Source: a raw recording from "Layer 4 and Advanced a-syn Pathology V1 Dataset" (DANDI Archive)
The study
Alpha-synuclein preformed fibrils, which seed Lewy-like aggregates, were injected into mouse primary visual cortex (V1). Neuronal calcium was imaged there in vivo, to follow layer 4 activity 3-6 months after injection and, in another mouse line, activity at an advanced stage of pathology.

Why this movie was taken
It is one of many runs, spontaneous or with visual stimulation, collected across mice and ages. This is a spontaneous run, with no stimulus listed, in a live Scnn1a-Cre:GCaMP8s mouse 4 months after injection; the file does not say whether it received fibrils or was a control. Two-photon imaging of GCaMP8s, mainly in layer 4 excitatory neurons; it brightens when they fire and does not label aggregates. Left: fluorescence, fixed contrast. Right: dF/F in the same field against each pixel's 30th percentile in this clip, black 0% to white +153%; fine speckle is noise, embossed edges are tissue motion. Raw rate 10 Hz, four frames averaged, so 0.4 s per movie frame; 0-59.6 s, cut from late in the run (raw frames 2298-2897 of 3000). Averaging blurs fast events. Frames were rigidly aligned (shifts up to 4 px) and smoothed; bleaching is uncorrected. Scale not recorded; orientation may be rotated or mirrored.

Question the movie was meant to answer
Without a listed stimulus, which cells change in calcium signal, when, how strongly, and how are these changes related across the field?

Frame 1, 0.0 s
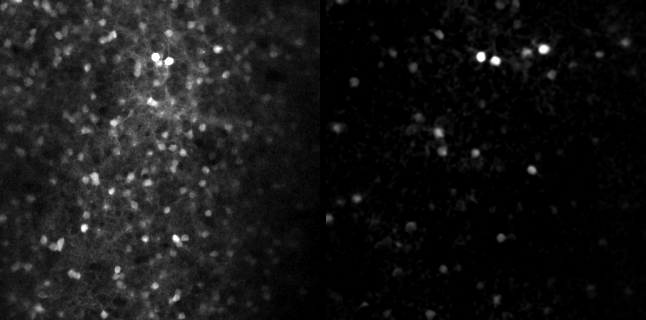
This is a sheet of layer 4 in a living mouse's visual cortex, where several hundred mostly excitatory somata sit in a haze of neuropil made of dendrites and axons. In V1, layer 4 neurons normally receive thalamic input and excite one another and layer 2/3, under the control of local inhibitory cells. Spikes open voltage-gated calcium channels, and GCaMP8s brightens as calcium rises, then dims as calcium is cleared. With no listed stimulus, the run probes ongoing activity, which probably reflects recurrent, thalamic and brain-state drive. Seeded alpha-synuclein could alter that activity, but this animal's treatment is unknown and the reporter does not show aggregates.

At this moment activity is sparse. Two neighbouring neurons and a third a short distance away are at or above the +153% ceiling, so their calcium is well above their own baselines. Perhaps a dozen or more others are modestly raised and scattered between quiet cells. Many somata that are bright in raw fluorescence show almost no dF/F, so their brightness probably reflects expression or resting calcium. The neuropil is near baseline too, arguing against a field-wide burst. One frame cannot separate fresh firing from decaying calcium, or show that the neighbouring pair is coupled.

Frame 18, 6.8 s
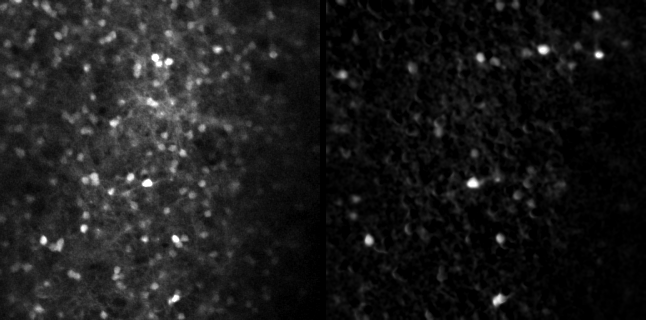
Activity passes from one small set of layer 4 neurons to another, while most cells stay near baseline. The neighbouring pair dims together from about 2.8 to 6.4 s, but by 4.8 s one is already brighter than its partner, and it stays so at 6.8 s, so their firing probably differs. GCaMP8s usually decays within about a second after brief firing, so this slow fall probably reflects tapering spikes or slow calcium clearance. The third neuron stays near the ceiling, probably through sustained or repeated firing. At 2.8-3.2 s a patch of neuropil around a left-of-centre neuron brightens and then fades, fitting a brief local drive.

Between 4.0 and 4.4 s, a central neuron, one at the lower left and one near the lower edge all become strongly active, though far apart. Their similar timing could reflect shared input or chance. The central neuron dims at 5.2 s and then surges to the ceiling by 6.4 s, probably as a second burst, with a faint process beside its soma that may be a calcium-filled dendrite. Two more cells rise at the upper right by 6.8 s. The diffuse texture then is embossed by motion, but average neuropil fluorescence also rises, by up to about 9% in the upper field, which sideways motion alone would not produce, so weak neuropil drive is likely too.

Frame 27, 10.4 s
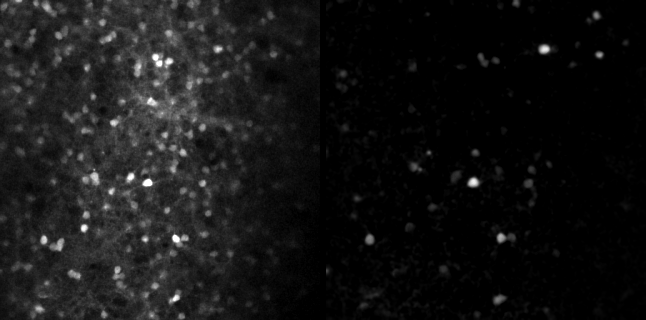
Activity remains confined to a few layer 4 neurons, some holding high calcium while others respond briefly. The central neuron and the third cell from the opening stay near the ceiling, probably through repeated firing, as one brief burst should have decayed. The original pair fades again and the lower-left neuron declines slowly. The lower-edge neuron instead returns to the ceiling at 8.0 s, its third peak after those at 4.0 and 6.4 s, and drops by more than half by 10.0 s, so it fires in bouts. Just above the central neuron, another cell peaks around 8.8 s and is nearly back down by 10.4 s, so the two share a brief rise but not the same duration. Below them, a fading neuron re-brightens by 10.4 s and an adjacent cell rises, possibly through shared input.

At 7.2 s, neuropil across the upper field brightens by about 10% and fine processes appear, including one rising from a spot beside the central soma; at 8.8 s, another runs toward its lower left. These may be calcium-filled dendrites or axons. The rise is gone 0.4 s later and the tissue structure shows no clear change of focus, so brief synaptic and axonal drive is the likelier cause. The embossed texture at 9.2 s is mostly motion.

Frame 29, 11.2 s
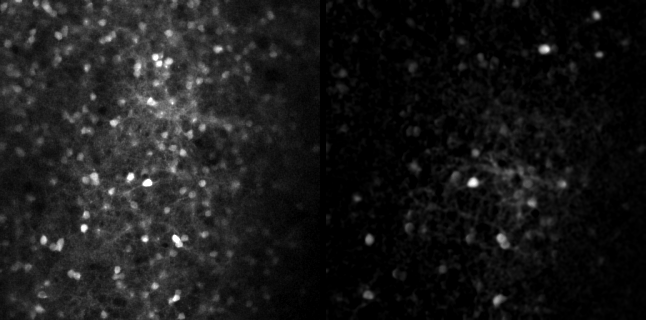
A local patch of layer 4 neuropil switches on to the right of the central neuron. At 10.8 s a faint mesh of calcium-filled processes appears, and by 11.2 s it is stronger and wider, with branching strands and many quiet somata left as dark gaps. Such a mesh, growing over two frames without a matching rise elsewhere, fits real activity in dendrites and axons better than embossing, and strengthens the case for neuropil drive raised at 7.2 s; a small depth shift could still contribute. The likely cause is shared synaptic input and local axonal firing, mostly too weak to fire the somata strongly.

A few cells within or beside the patch do rise: one at its right edge and one below it. Farther down, a cell touching the previously bright neuron brightens as that neuron's other neighbour fades, so adjacent cells still fire at different times. The central neuron stays near the ceiling throughout, so its sustained activity began before the patch and probably has a separate drive.

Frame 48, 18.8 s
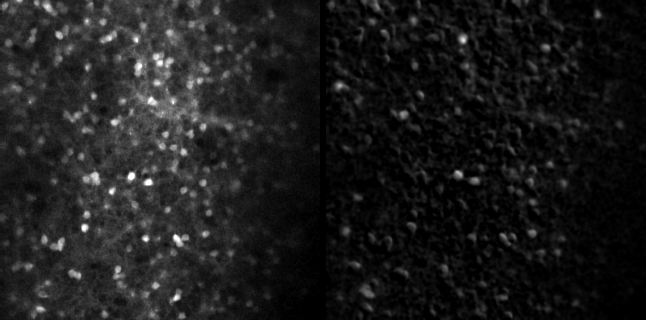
The local patch of layer 4 neuropil switches off and then briefly on again, now within a wider activation. Its mesh has halved by 11.6 s, so the drive at 11.2 s was short, and a faint, even haze of about 5% replaces it across much of the field until 12.8 s, when a lower-left neuron fires strongly. At 14.8 s the mesh returns in much the same place, about as strong as before, while neuropil above it brightens by roughly 10%; half of this is gone by 15.2 s. A neuron below the patch, also raised at 11.2 s, reaches the ceiling at 15.2-15.6 s. The recurrence favours repeated synaptic drive and local axonal or dendritic activity over a one-off depth shift.

The central neuron dims as the patch fades, climbs with it from 14.8 s, peaks at 16.0 s and declines by 17.6 s. That weakens my earlier suggestion of a separate drive; the two may share input, though its activity began before the first patch. The upper-right neuron instead falls slowly throughout, probably through tapering spikes.

At 17.6 s the neuropil is near baseline with few cells raised. By 18.4 s a neuron near the top has fired strongly, and by 18.8 s the central neuron's left neighbour exceeds the central one. Motion embosses the tissue, so smaller somatic rises are unreliable, but average neuropil fluorescence also rises by about 7%. Sideways motion should not do that, so weak broad drive probably accompanies the movement.

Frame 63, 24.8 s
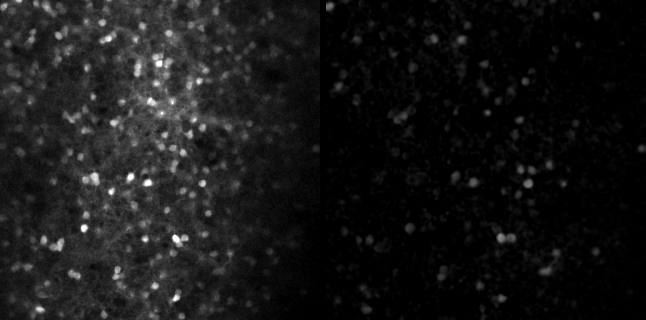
Layer 4 activity moves through a short run of local episodes and then settles. As the motion artefact weakens, the central neuron's left neighbour reaches the ceiling at 20.0-20.8 s, then declines over about 4 s, probably through tapering spikes. By 20.8 s, nearby cells just above and below the top neuron are strongly active, and streaky processes and hazy neuropil brighten around them by up to about 15%. These probably include calcium-filled dendrites, though residual movement could sharpen their edges.

At 21.6 s that upper group is starting to fade while other cells, lower and to the right, are raised amid neuropil signal that still covers the upper and right field. A small set in this region is active again at 24.0 s, and at 24.4 s a separate patch lights up at the lower right around one cell for less than a second, so local inputs probably recruit different cells in turn; these frames do not establish a travelling wave. By 24.8 s the neuropil is near baseline, and the remaining raised cells, including an adjacent pair lower down, stay well below the ceiling. The earlier motion may reflect animal movement and arousal, which alter V1 firing in other work, but behaviour is not shown here.

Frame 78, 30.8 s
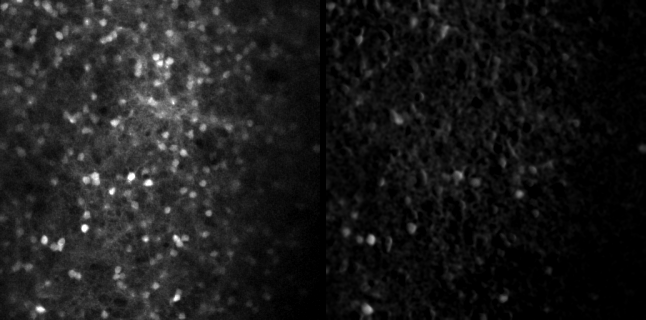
A local episode lasting about two seconds interrupts the quiet, after which layer 4 activity shrinks to a few cells. At 25.6 s the central neuron brightens along with two neurons well apart at the lower left. Around one of these, a neighbouring cell and a small patch of neuropil also rise, stay raised to about 27.6 s and are gone by 28.0 s. This fits a shared input reaching somata and nearby processes, though chance overlap is possible. The adjacent pair lower down peaks together at 25.2 s, one cell about half as strong as the other, and both fade over the next second or so. Unlike earlier neighbours, these two keep similar time, so they may share input.

One lower-left neuron holds its signal through 30.8 s, probably by repeated firing, and a cell near the bottom edge jumps at 28.4 s and stays high, while most others fade by 29.6 s.

At 30.4-30.8 s diffuse signal spreads across much of the upper, central and left field, leaving soma-sized dark gaps. Its embossed edges show tissue movement, but neuropil there also gains roughly 7-12% in average fluorescence while the far lower right gains almost none. Sideways movement would not add that light and the focus looks unchanged, so a brief, wide neuropil drive accompanying the movement is the likelier reading. The apparent rise in the central neuron's left neighbour remains uncertain.

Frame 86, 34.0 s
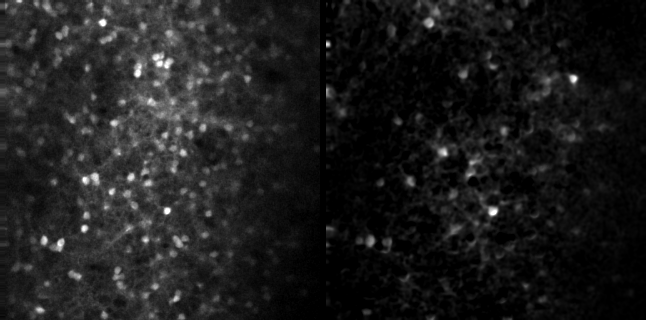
Layer 4 goes from near-quiet to a new local episode, with tissue movement in between. The diffuse signal at 30.8 s is almost gone 0.4 s later; its quick end resembles earlier neuropil episodes and does not by itself separate drive from movement. The speckled, embossed texture at 32.0-32.4 s limits what can be read there.

At 32.8 s neuropil across the upper and left field brightens by roughly 10-17%, and within it a left-central neuron lights up together with a long process reaching up and to the right from its soma, probably a calcium-filled dendrite. By 33.6 s the process has faded while the soma stays modestly raised. Thin dendrites usually clear calcium faster than somata, though a depth shift could also hide it. A neuron toward the upper right rises by 32.8 s and nears the ceiling by 34.0 s, beside hazy neuropil.

At 34.0 s a branching mesh brightens around the centre, with quiet somata as dark gaps and two neurons within it strongly active. A third, at its lower edge, goes from about +50% to the ceiling within one frame, which points to an abrupt burst. This fits local shared drive, although residual motion may sharpen the mesh. The lower-left neuron dips but stays raised, while the bottom-edge cell fades.

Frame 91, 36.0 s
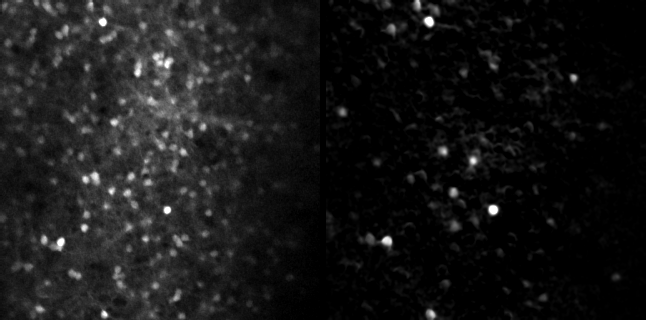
Layer 4 builds from the central episode into a broader one, and when the neuropil signal collapses, a few neurons are left still strongly active. The mesh spreads through the central and upper field and peaks at 34.8 s, about 12-20% above baseline over most of the field, then thins and is gone by 36.0 s. This fits about a second of shared synaptic and axonal drive. The tissue pattern also departs most from its usual form at 34.8 s and recovers afterwards, so a depth shift probably alters both the strength of the mesh and its loss.

The neuron at the lower edge of the mesh, already at the ceiling at 34.0 s, stays there. A top neuron comes close by 34.4 s and holds from about 35.2 s. Both probably keep spiking after the shared input wanes. The upper-right neuron instead declines. At the lower left, the right-hand neighbour of the persistently raised cell jumps to near the ceiling at 34.4 s and overtakes it, another case of adjacent cells diverging.

At 34.8 s a bottom-edge neuron brightens with two branches forming a V above its soma, probably dendrites. The branches fade by 36.0 s while the soma stays bright, as at 32.8-33.6 s, though here the change of focus may have hidden them.

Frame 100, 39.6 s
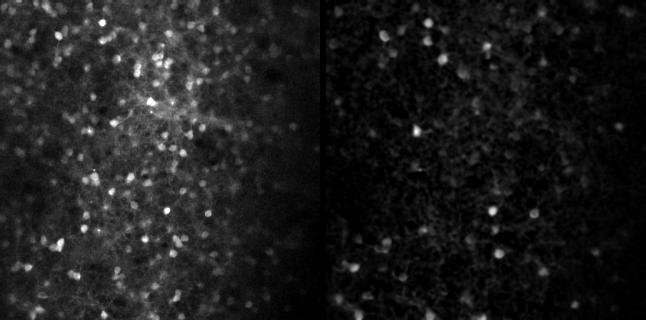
Layer 4's central episode ends, and a weaker but wider activation builds. The two most active central neurons dim sharply by 36.8 s, while the ceiling-level cell below them and the top neuron decline slowly, probably through tapering spikes. A lower-left neuron brightens by 36.8 s with short processes at its soma, holds through 38.4 s and then fades.

From 37.6 s a left-central neuron climbs steadily and is near the ceiling by 39.6 s, more like accumulating spikes than one brief burst. Several upper cells and others in the lower right join it by 39.2-39.6 s, as a fine neuropil haze, about 7% on average, spreads across much of the field. With little embossing, this fits broad, weak synaptic and axonal drive recruiting a few somata.

An upper-central soma gains about a third in fluorescence between 38.0 and 38.8 s, with a thin process beside it, and ends about 40% above its own baseline. It had sat below baseline since about 31 s, so recovery from the depth shift may supply part of its rise. However, the tissue pattern had largely returned by 37.6 s, so calcium entry probably supplies the rest.

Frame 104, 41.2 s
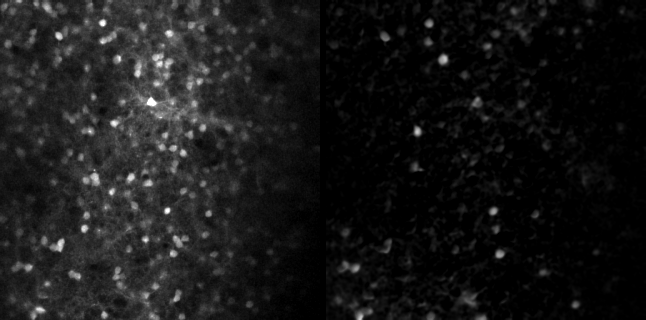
Layer 4's broad, weak activation ends rather than building further. The neuropil haze, at its strongest at 39.6 s, thins by 40.0 s and is largely gone by 40.4 s. A faint streaky texture returns at 40.8 s, but it is too brief and weak to establish renewed drive. The wide activation therefore lasted little more than a second, as short as the local episodes before it.

The recruited neurons outlast the haze and part ways. The left-central cell declines slowly from its peak and an upper neuron stays strongly active, probably through continued spiking, while a lower-right cell fades by 41.2 s.

New activity is local. A central soma rises gradually, and near the bottom edge a cell or patch brightens by 40.8 s with short radiating processes, probably calcium-filled dendrites. Small cells toward the upper right rise at the same time, but mild embossing makes these weak increases uncertain.

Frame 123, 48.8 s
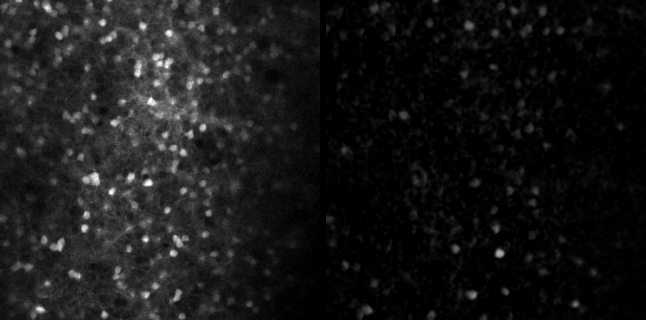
Layer 4 quiets, passes through two local episodes and quiets again. By 43.6 s the left-central and upper neurons have faded, as have the processes at the bottom edge. From 44.0 to about 46 s a patch along the upper-right border brightens by roughly 15-20%, with several somata raised inside it, one to about +100%. It is one of the longest local episodes so far, fitting sustained shared drive, although embossing blurs its edges. The upper neuron surges again by 44.8 s and is weak by 47.6 s, so it is firing in repeated bouts. In the lower-left pair, the right cell leads at 41.2 s but the left leads from 42.4 s, peaks around 44.4 s and outlasts it, again showing separate firing in adjacent cells.

At 46.0-46.4 s, lower-central neuropil brightens with a few nearby somata and a streak-like process, then mostly fades by 47.6 s. This fits brief shared drive, though tissue motion may sharpen the wider haze. A top neuron and its surroundings rise at 47.6 s; by 48.8 s the haze is gone and the soma remains moderately raised.

One lower-central neuron stays raised throughout and is the strongest at the end, probably through repeated spiking. Several other cells remain weakly raised.

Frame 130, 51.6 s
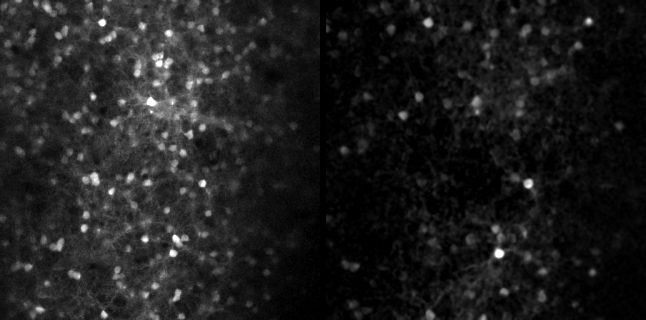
Layer 4 passes through a short rise of upper neuropil, settles, and then builds a new episode in two separate neuropil patches. The texture at 49.6 s is partly motion, but at 50.0 s, with embossing weaker, neuropil is still about 10% up near the top and some 7% over the field, so a brief, broad drive is likely; it fades by 50.8 s. The persistent lower-central neuron dims slightly until 50.0 s, re-brightens by 50.8 s and nears the ceiling at 51.6 s, which supports repeated bouts of spiking rather than slow clearance alone.

Weak haze appears around and below it at 50.8 s as an upper-central neuron rises. By 51.2-51.6 s, haze has strengthened around both, while neuropil between them stays darker. With little embossing and no sign of a focus change, this fits shared synaptic and axonal drive reaching two local networks. Streaks below the lower-central cell are probably calcium-filled dendrites or axons.

A neuron right of centre goes from near baseline at 50.8 s to near the ceiling at 51.6 s, probably in a strong burst. Top and upper-right cells also rise, while a lower-right cell that peaked at 50.0-50.4 s is already fading.

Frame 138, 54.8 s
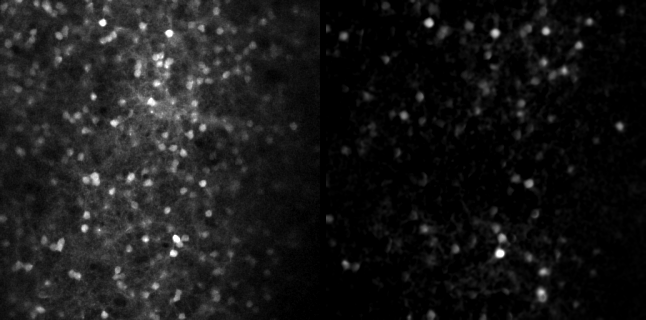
Layer 4's two-patch episode ends in the lower field within about a second, the upper field brightens once more, and individual neurons remain active before a weaker local recurrence. Around the lower-central neuron, haze and radiating processes peak at 52.0 s, about 20% above baseline, as two cells just above it brighten, then fade by 52.8 s, before embossing appears. This favours a real end to shared synaptic and axonal drive. The lower-central neuron stays at the ceiling throughout, probably through continued spiking, while the right-of-centre neuron drops quickly by 52.8 s and then stays moderately raised.

Upper-right cells take turns: one peaks around 52.4 s, another at 53.2 s and a third at 54.0 s. At 53.2 s the tissue is embossed by motion, yet upper neuropil also gains 10-18% in average fluorescence, more than movement alone should add, while the lower patch keeps fading. It collapses by 53.6 s. The tissue pattern shows no clear change of focus, and the upper-central soma only dims by about 10%, so the darker neuropil afterwards probably reflects the end of that drive.

By 54.4-54.8 s, the two cells above the lower-central neuron brighten again amid faint haze, and a lower-right cell rises strongly, perhaps through renewed local input.

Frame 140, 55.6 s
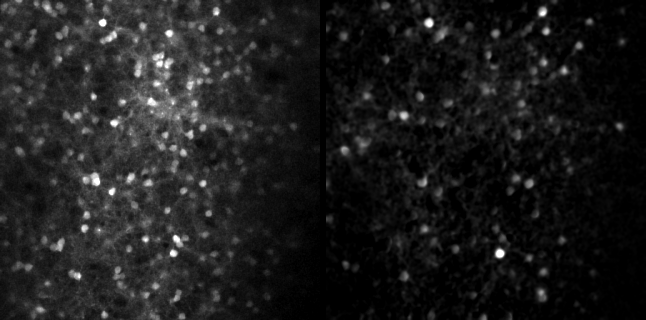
Layer 4 shifts from the lower local recurrence to a broad, weak activation in the upper and left field. The two cells above the lower-central neuron fade by 55.6 s and the lower-right cell declines, so that recurrence was brief. The lower-central neuron stays at the ceiling, and the top neuron, strongly raised since about 52 s, joins it there at 55.2 s, both probably through continued spiking.

Upper neuropil brightens at 55.2 s as a neuron near the upper-right border jumps from near baseline to near the ceiling, with a thin process leading toward its soma that is probably a calcium-filled dendrite. The process fades within 0.4 s while the soma stays bright, as in earlier soma-process pairs.

By 55.6 s, weak haze, about 7% on average, extends through the centre and left, a left-central neuron strengthens and cells near the left edge rise. Weak shared synaptic and axonal drive could recruit these scattered cells; streaky texture at 55.2 s and crescent-shaped somata show that tissue motion sharpens the haze, but motion alone would not add this much light.

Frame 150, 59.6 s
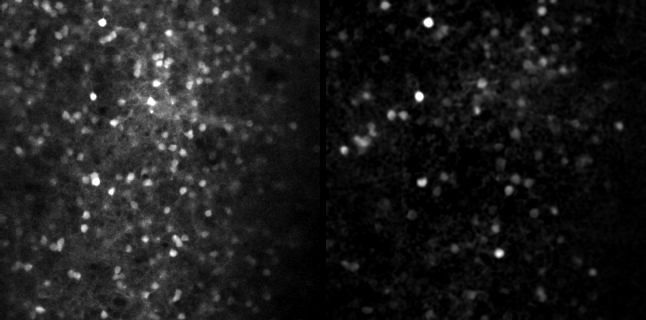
Layer 4 ends the clip with a few neurons strongly active and one last episode. A neuron left of centre, modestly raised at 55.6-56.4 s, jumps to near the ceiling at 56.8 s and stays there, probably through a burst followed by sustained spikes. A thin process, probably a dendrite, is faintly visible above it until 58.8 s and fades by 59.6 s while the soma stays bright. The nearby left-central neuron instead dims.

The broad haze peaks at 56.8-57.2 s and has halved by 57.6 s. Motion embosses it, but neuropil through the middle and upper field gains roughly 10-18% while most of the lower edge gains much less, so a real, wide drive probably carries most of it. At 58.4 s smoother haze grows in the upper centre, and by 58.8-59.2 s it spreads over much of the upper and left field, as a small cluster near the left edge brightens again. Both weaken by 59.6 s, leaving two upper-central spots or somata raised. This fits brief shared synaptic and axonal drive.

The top neuron stays at the ceiling, while the lower-central one dims slightly. Across the clip, brief neuropil episodes often recruit nearby cells, but individual neurons keep their own timing; alpha-synuclein's role cannot be judged here.

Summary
Layer 4 excitatory neurons normally combine thalamic and recurrent input; their spikes admit calcium, which GCaMP8s reports. Here activity stayed sparse: at any moment a few somata, up to roughly a dozen, were strongly active while most stayed near baseline. A neighbouring pair and a third cell led at 0 s. Local neuropil lit up at 10.8-11.2 s and again, within a wider rise, at 14.8-15.2 s, probably through shared synaptic and axonal drive. Other short episodes followed around 20-24, 25.6-27.6, 34-35.2, 44-46 (upper-right border), 46.4 and 51-52 s, with a last one at 58.4-59.2 s. Each involved a few somata, some of which stayed bright after the neuropil faded. By 36.0 s a top neuron and one in the lower centre were at the ceiling. The top neuron was only faintly raised at 48.8 s but was back at the ceiling from 55.2 s to the end, so it was active in separate bouts. Tissue motion embossed the field, notably at 18.8, 30.8 and 53.2 s, but average neuropil fluorescence rose then too, by about 7-12%, so wide drive probably accompanied the movement. A depth shift probably altered signals around 34-36.5 s.

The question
Partly answered. The movie shows well which somata change and roughly when: different small sets are active at 0, 36.0, 48.8 and 59.6 s. Strength is only ranked, because the strongest cells exceed the +153% ceiling, baselines come from this clip and spikes are not counted. Relations across the field differ by compartment. Neuropil varies together, with correlation about 0.9 between nearby patches falling to about 0.5 across the field, as in other V1 work (PMC5519560); a change in overall brightness could add to this. Active somata follow their local neuropil only moderately (about 0.4) and, with part of the neuropil signal subtracted, each other hardly at all (below 0.1 even for neighbours). Local neuropil and nearby somata can rise together (11.2, 34.0, 51.6 s), yet adjacent cells often diverge (6.8, 34.4, 42.4 s), with an exception at 25.2 s. Shared input is likely but unproven, and no travelling wave is established. Broad changes at 18.8, 30.8 and 56.8 s coincide with motion, which does not explain their added light. Alpha-synuclein's effect cannot be judged from one animal of unknown treatment.

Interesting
1. Some somata stay bright for many seconds, such as the third opening cell (0-10.4 s) and the lower-central neuron late in the clip. Sustained spiking is likelier than slow calcium clearance, since several re-brighten; moderate confidence. Test with simultaneous cell-attached recording, comparing fibril-injected and control mice.

2. Neuropil meshes brighten around quiet somata and recur in much the same place (11.2, 14.8 s). Local input may often stay below spike threshold; moderate confidence, as neuropil also carries axons of active cells and light from other depths. Test by imaging several depths quickly with a calcium-insensitive reference, and with axon- and soma-targeted sensors.

3. Thin processes fade while their probable parent somata stay bright (32.8-33.6, 34.8-36.0, 55.2-55.6 s). Small dendrites may clear calcium faster, or dendritic input may end before firing does; low to moderate confidence, since processes easily leave focus, especially at 34.8-36.0 s. Test with sparse labelling, structural tracing and fast volumetric imaging of single cells.

